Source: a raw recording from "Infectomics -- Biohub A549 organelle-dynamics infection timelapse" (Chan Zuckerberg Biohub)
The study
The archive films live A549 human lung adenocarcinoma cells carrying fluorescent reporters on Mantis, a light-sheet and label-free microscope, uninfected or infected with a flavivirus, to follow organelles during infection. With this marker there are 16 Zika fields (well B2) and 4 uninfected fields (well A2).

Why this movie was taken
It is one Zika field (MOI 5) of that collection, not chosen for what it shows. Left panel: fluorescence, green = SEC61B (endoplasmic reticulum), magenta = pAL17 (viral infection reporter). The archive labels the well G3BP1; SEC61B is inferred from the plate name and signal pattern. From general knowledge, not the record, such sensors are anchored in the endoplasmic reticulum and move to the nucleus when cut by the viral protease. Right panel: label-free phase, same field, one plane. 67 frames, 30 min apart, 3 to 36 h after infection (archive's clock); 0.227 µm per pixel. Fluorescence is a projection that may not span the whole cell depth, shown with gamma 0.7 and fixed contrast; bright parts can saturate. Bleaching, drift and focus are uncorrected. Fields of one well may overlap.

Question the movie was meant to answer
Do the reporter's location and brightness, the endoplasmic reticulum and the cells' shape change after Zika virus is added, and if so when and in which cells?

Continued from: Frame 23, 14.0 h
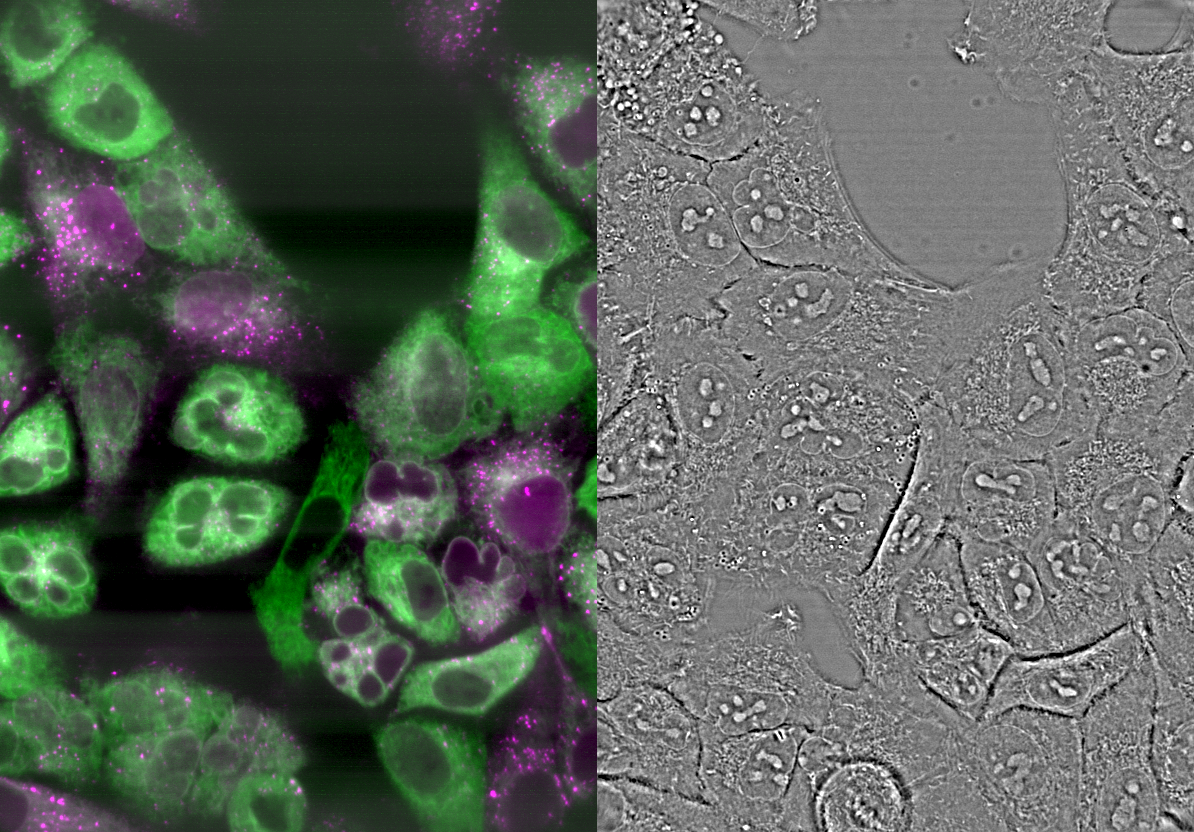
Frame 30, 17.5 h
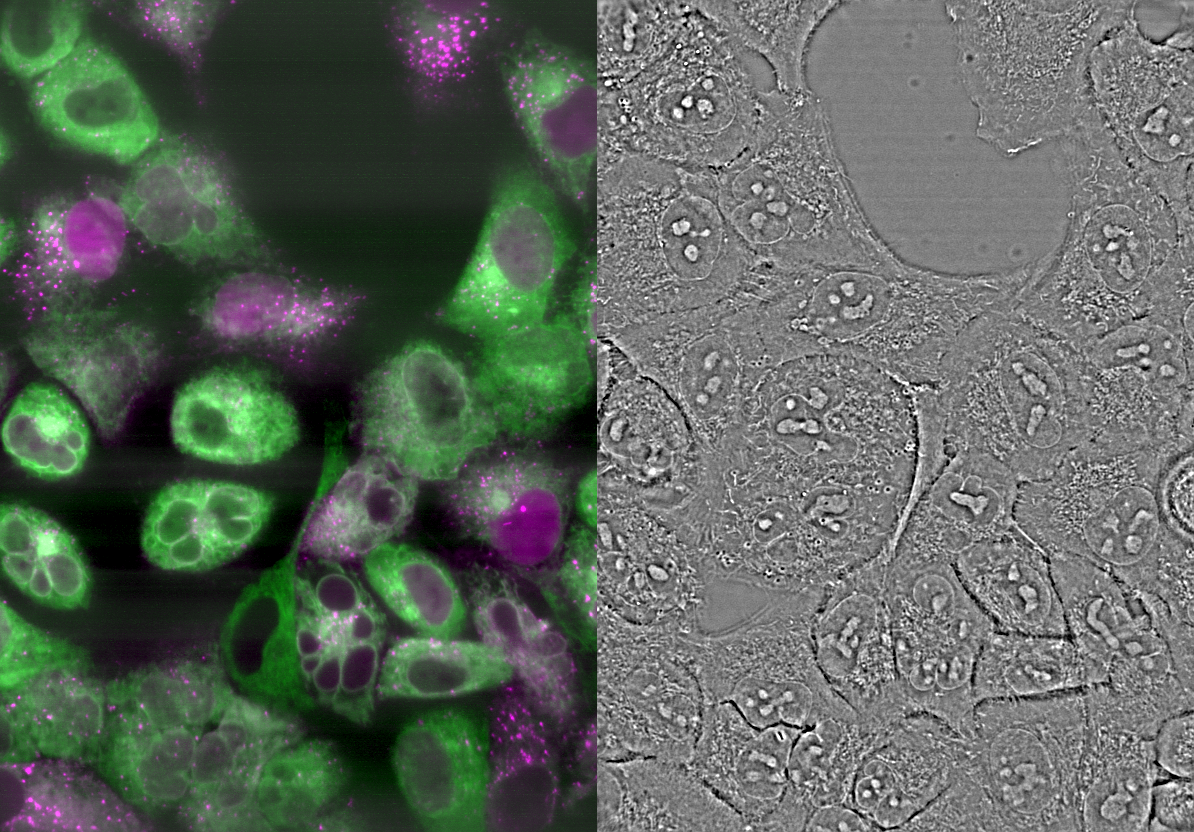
The two daughters below centre become one multinucleated cell, so that division ends in failed cytokinesis. A boundary still separates them at 16.0 h but is gone by 16.5 h, and by 17.5 h one outline surrounds a ring of SEC61B-lined nuclear compartments. An abrupt merger after about four hours apart fits regression of a persisting intercellular bridge, although fusion of separate daughters is possible. This adds to the multinucleation, but such nuclei predate any likely Zika effect. The rounded bottom cell blebs at 15.0 h and respreads, though its daughters cannot be identified securely.

pAL17 now gives its first convincing switch. The upper-left nucleus, steady until 15 h, brightens by about half at 16.0 h and stays up. Protease release is plausible, although the nucleus also becomes smaller, which could concentrate existing signal. The large nucleus right of centre is only slightly brighter than at 7 to 9 h, and its lobed neighbours stay low.

Both daughters of the earlier left-edge division gather SEC61B into a dense patch in the hollow between their nuclear lobes, building from about 13 to 14 h, and the upper one now shows faint nuclear pAL17. This could be early viral ER remodelling, shared by sisters that inherited the same infection, or thickening around the centrosome in contracted cells.

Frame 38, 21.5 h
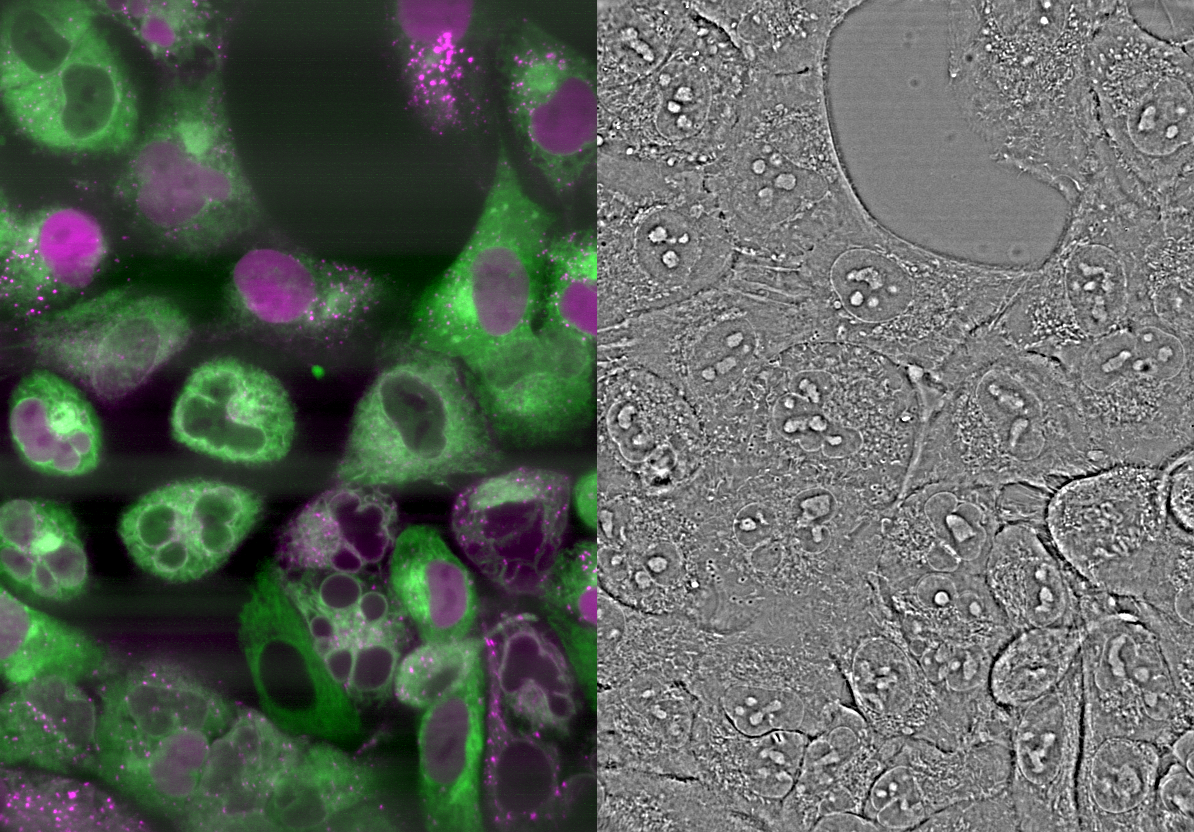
Several cells now pair a nuclear pAL17 rise with an ER change, the first pattern here that looks like Zika infection rather than ordinary remodelling. The nucleus below the gap and the upper-left one brighten through about 21 h. Smaller rises appear in the upper-left lobed cell, a contracted left-edge cell and the oval cell right of centre. In these last three, SEC61B also forms a dense juxtanuclear patch. Protease cleavage alongside ER gathering into replication sites would explain both, but dense patches without a clear pAL17 rise, and nuclear flattening, leave room for doubt. The multilobed cells below centre stay dark in their nuclei, so any response is uneven.

The large pAL17-rich nucleus on the right stays strong until 21.0 h; by 21.5 h that cell is round and its nuclear signal has dispersed. Envelope breakdown at mitotic entry probably releases it, so this is not a reversal of cleavage.

The pAL17-poor elongated cell retracts its process, which thins and leaves a SEC61B-positive fragment behind.

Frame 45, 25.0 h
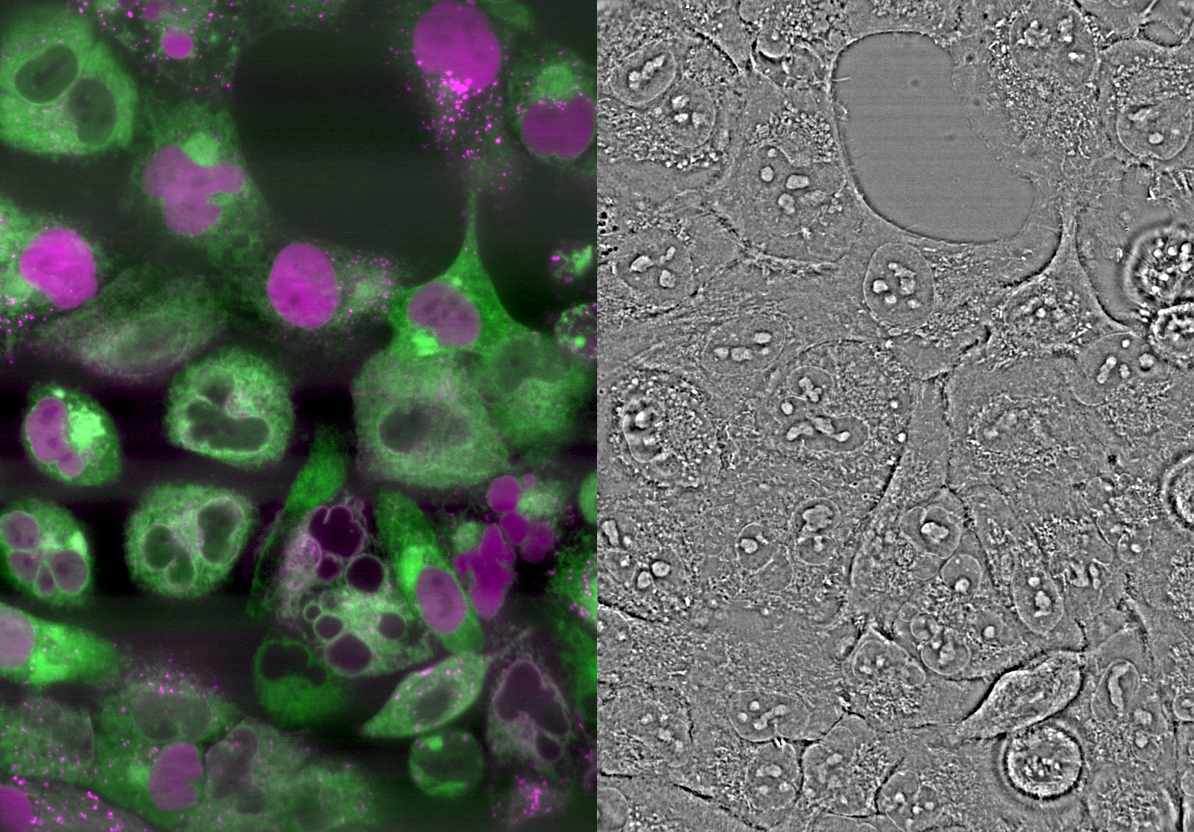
The infection-like response intensifies while cells keep dividing. The large pAL17-rich cell rounded at 21.5 h separates into two daughters by 22.5 h. Their nuclei regain pAL17 by 23.0 h and concentrate it strongly in clustered lobes by 24.0 h. Such fast refilling suggests the reporter was already soluble and was re-imported once the envelopes closed, as expected of a cleaved form, though cleavage is not directly shown. The lobes again link division to misshapen nuclei.

The pAL17-poor, dark-nucleus cell rounds at 23.0 h and apparently yields two SEC61B-positive daughters by 24.0 h. Two pAL17-positive cells, at the right edge and bottom, round and lose nuclear signal by 24.0 h. The first becomes two granular bodies by 25.0 h, so division or death remains possible.

Nuclear pAL17 rises further below the gap and in the upper-left lobed cell. SEC61B patches grow denser there, at the left edge and beside the oval nucleus, fitting viral ER remodelling. Multilobed neighbours remain largely dark, so the response stays uneven.

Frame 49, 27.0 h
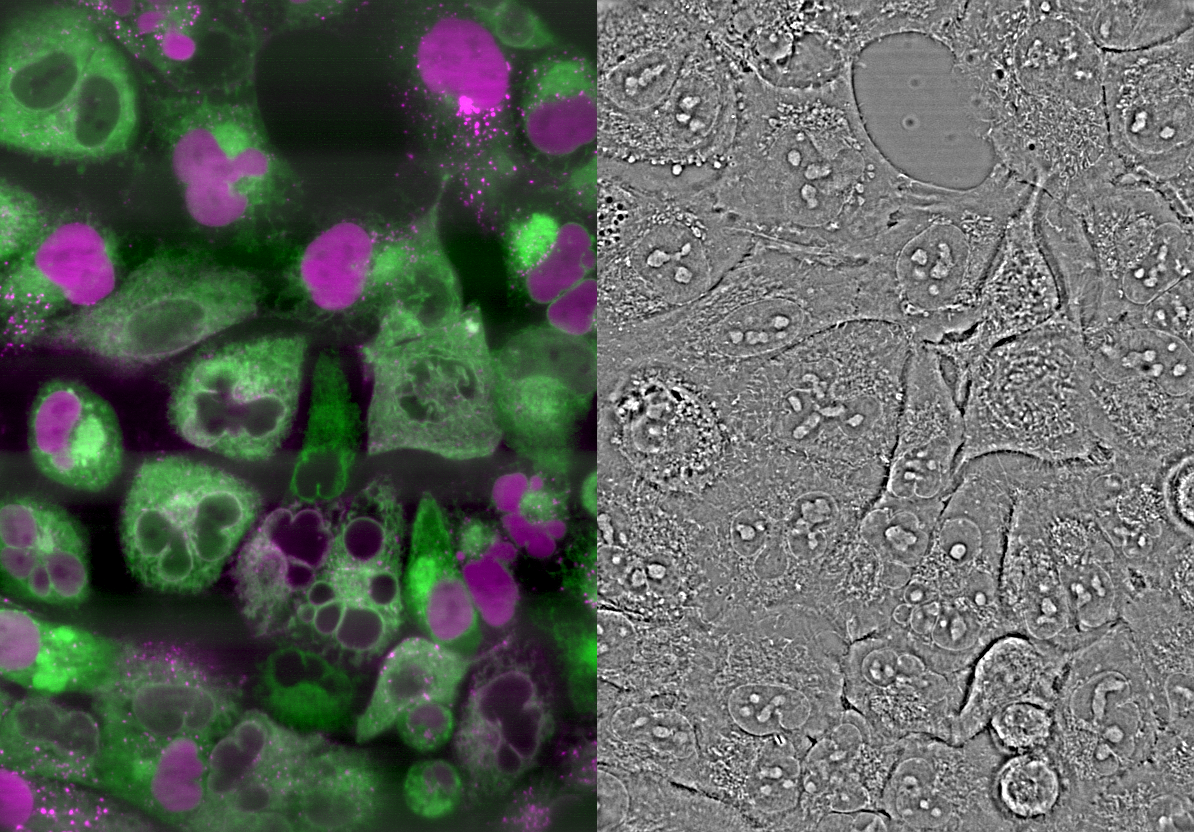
The infection-like cells are still dividing, so Zika has not yet blocked mitosis in them. The two granular bodies at the right edge were daughters, not dying fragments: they respread from 25.5 h, and by 26.0 h pAL17 fills their nuclei beside a dense SEC61B patch. The rounded bottom cell holds its chromosomes in a row, visible in phase, until 25.5 h, elongates at 26.0 h and is two small round daughters by 26.5 h. It took about 2.5 h from envelope breakdown to division, against about 1 h in the large pAL17-rich cell earlier, so its spindle checkpoint may have been slow to clear. A weak pAL17 signal is already back in its daughters' nuclei at 27.0 h.

Two touching cells right of centre then lose their nuclear envelopes between 26.5 and 27.0 h. In the triangular one, nuclear pAL17 disperses and the SEC61B patch beside it dissolves; in its dark-nucleus neighbour, SEC61B folds present from about 25.5 h become sheets crossing the nucleus. Mitotic entry is likely for both. The close timing may be coincidence, though shared cytoplasm or injury is possible; division or respreading will tell.

The upper-left lobed cell keeps both its SEC61B patch and its nuclear pAL17, so its response is sustained. Multilobed neighbours stay dark.

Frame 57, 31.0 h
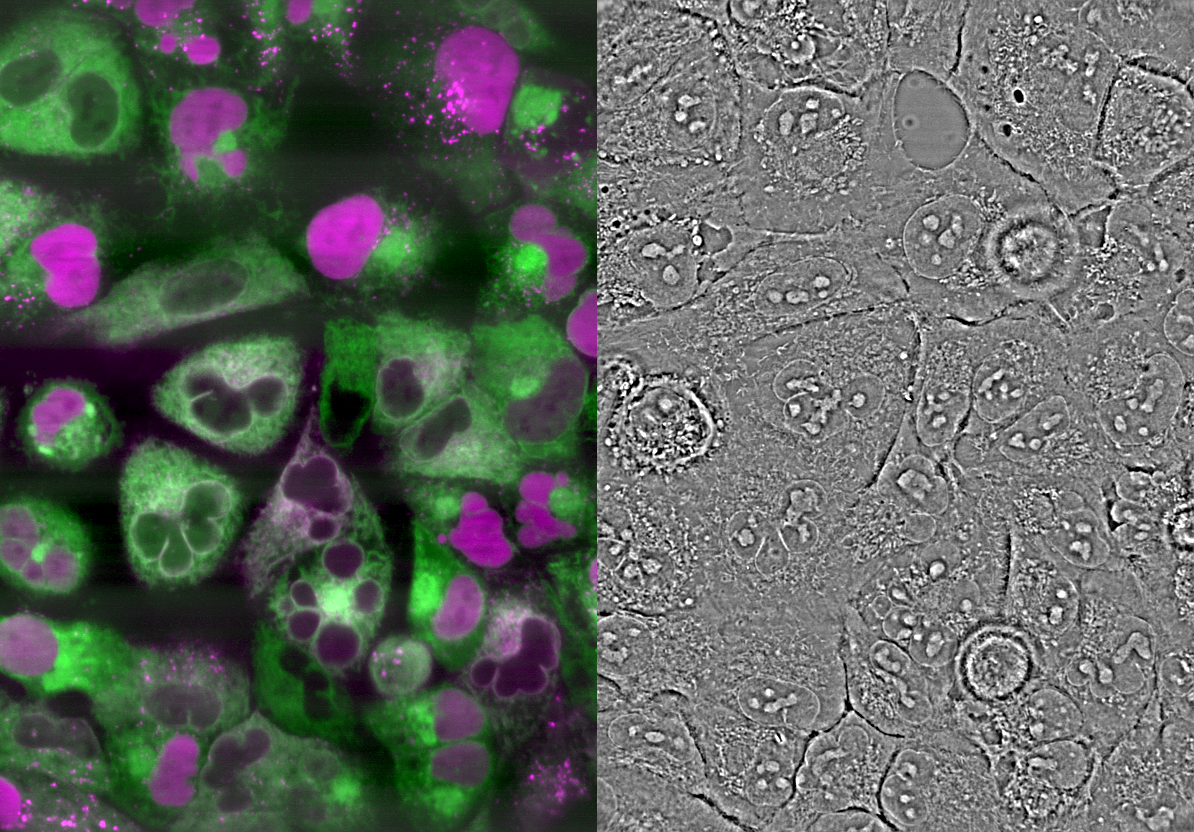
The infected cells now differ in how mitosis ends. The dark-nucleus cell divides normally: by 27.5 h SEC61B forms concentric sheets around a clear centre, typical of mitotic ER, and by 28.5 h there are two daughters. They respread with single, fairly smooth nuclei, so division need not produce lobes. The pAL17-positive triangular cell rounds at 27.5 h but stays round in phase through 31.0 h as its fluorescence fades, and a second cell, above the bottom daughters, stays round from 28.5 h. Mitotic delay or death would fit either, though lifting out of the imaged depth could explain the fading. The bottom daughters respread with pAL17-filled nuclei and dense SEC61B nearby.

The contracted left-edge cell loses its single dense SEC61B patch between 27.5 and 29 h. Several small clumps remain near its rim, a fringe of blebs becomes prominent in phase, and its nucleus keeps its pAL17. ER collapse under cortical stress, perhaps early cytopathic injury, would fit, but uninfected cells in this dataset can carry a similar fringe for hours and flatten again.

In the multinucleated cell below centre, SEC61B condenses between the nuclei from about 29.5 h while they stay dark. This could be viral ER remodelling without detected cleavage, or simply crowding around the centrosome.

Neighbours continue closing the upper gap, so migration persists.

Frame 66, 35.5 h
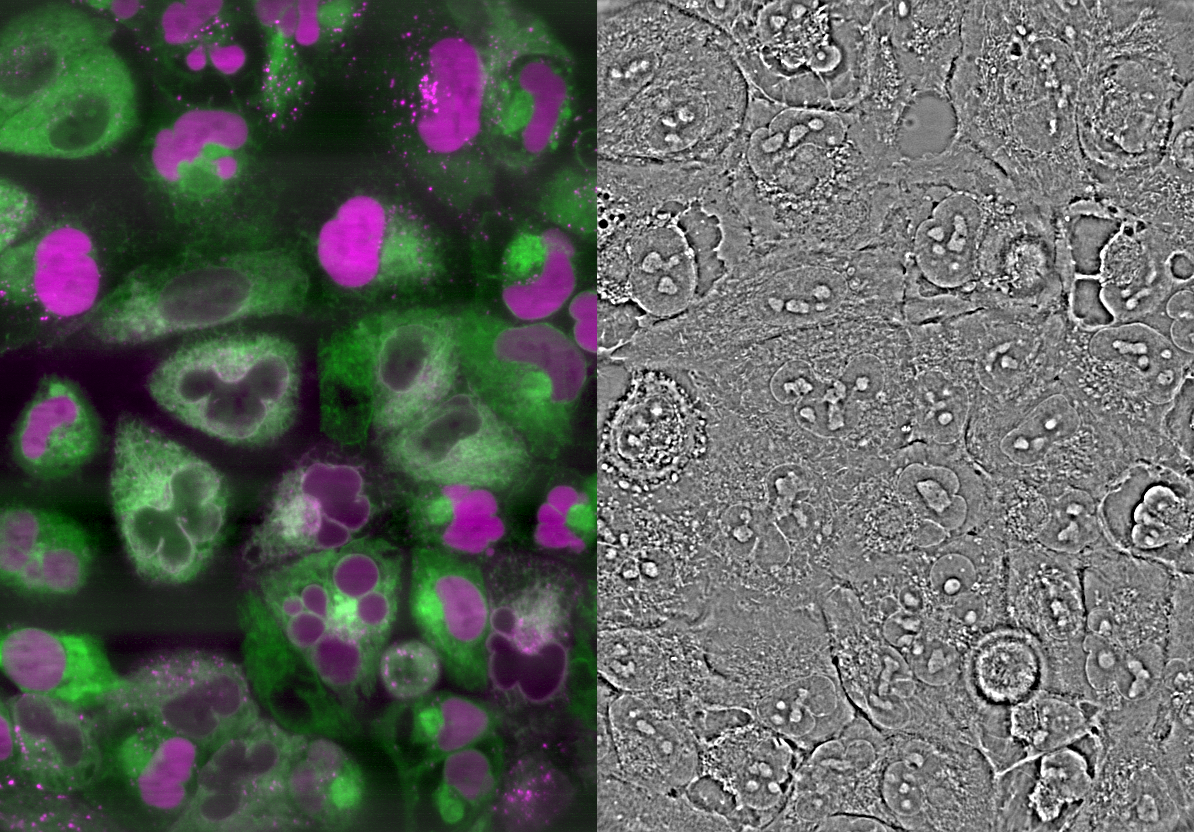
The viral response now reaches cells that had held out, and strongly positive cells begin losing their hold on neighbours. In the multinucleated cell below centre, pAL17 rises in every nucleus, gradually from about 32 h, and roughly doubles by 35 h. SEC61B condensed between those nuclei two to three hours earlier, so viral ER remodelling preceding detectable cleavage is possible; but an uninfected multinucleated cell in this dataset also gathers SEC61B between its nuclei for hours, so crowding is not excluded. The patch loosens at 35.5 h. The lobed cell above it gathers SEC61B in its nuclear hollow by 35.0 h, with only a slight nuclear pAL17 rise so far, while the two multilobed cells to their left stay largely dark. At the right, a SEC61B-rich cell also gains nuclear pAL17 gradually.

The upper-right cell divides. Its nuclear pAL17 is dispersed by 31.0 h, it rounds with condensed chromosomes by 32.0 h, blebs and separates from a second body at the field edge at 33.0 to 33.5 h, and by 34.5 h pAL17 fills its curved nucleus. Division therefore still succeeds in a pAL17-positive cell this late.

Gaps open beside several pAL17-rich cells from about 33 h, possibly early cytopathic contraction. Of the two persistently round cells, the upper one shrinks, favouring death; the lower has stayed round for 7 h, too long for normal mitosis.

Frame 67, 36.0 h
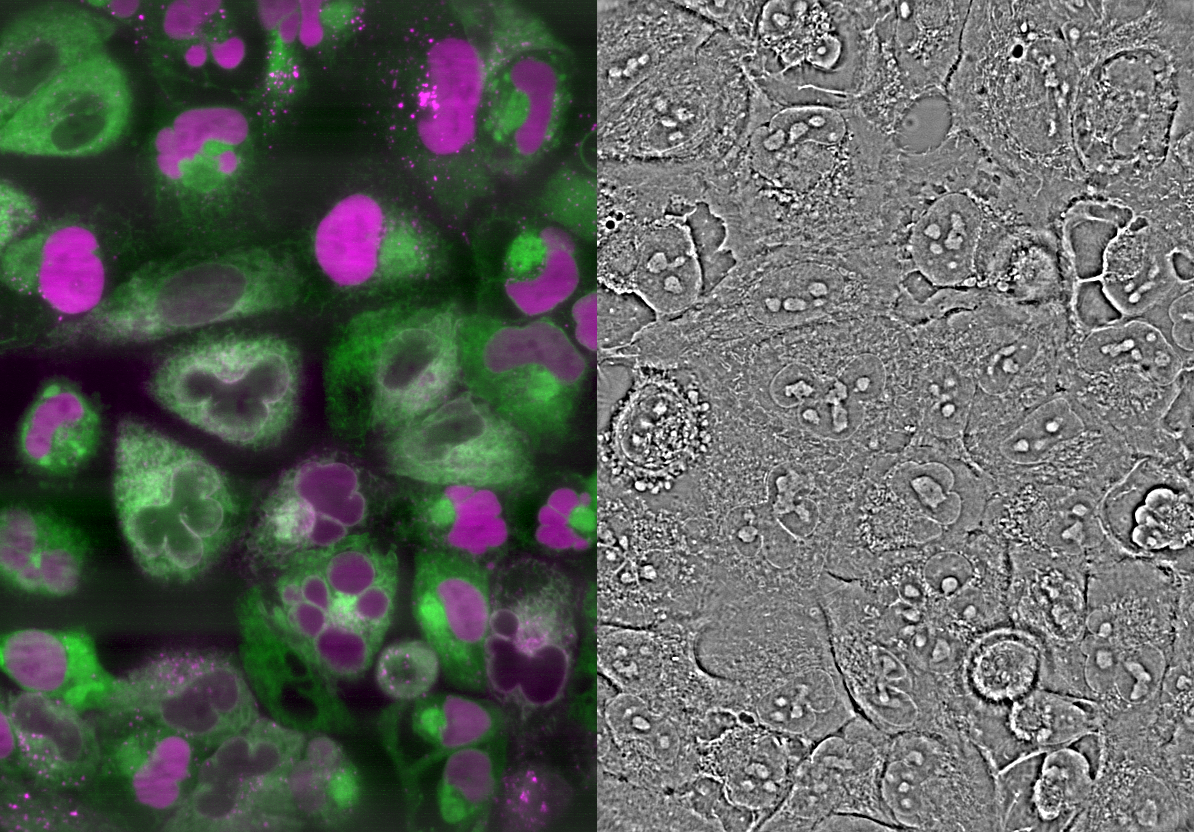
The infected monolayer ends with its uneven response intact and a little more contraction. pAL17 still fills the nuclei of the multinucleated cell below centre while its SEC61B patch disperses further, and it now rises clearly in the lobed cell above. The two multilobed cells to their left stay largely dark. The contracted left-edge cell keeps its fringe of blebs and its scattered SEC61B clumps, without new change. A new gap opens beside the strongly pAL17-positive cell with the oval nucleus, as expected if adhesion is weakening. The lower persistently round cell has not respread.

Overall, nuclear pAL17 rises became convincing around 16 to 21 h and spread cell by cell, often with juxtanuclear SEC61B condensation. Two uninfected fields of this dataset never show nuclei filled to this degree, so Zika protease activity with ER remodelling is the best explanation. Dark nuclei could reflect slow infection, no infection or low reporter. Misshapen nuclei, contraction and long-lived bleb fringes also occur in the uninfected fields, so they are not specific to infection.

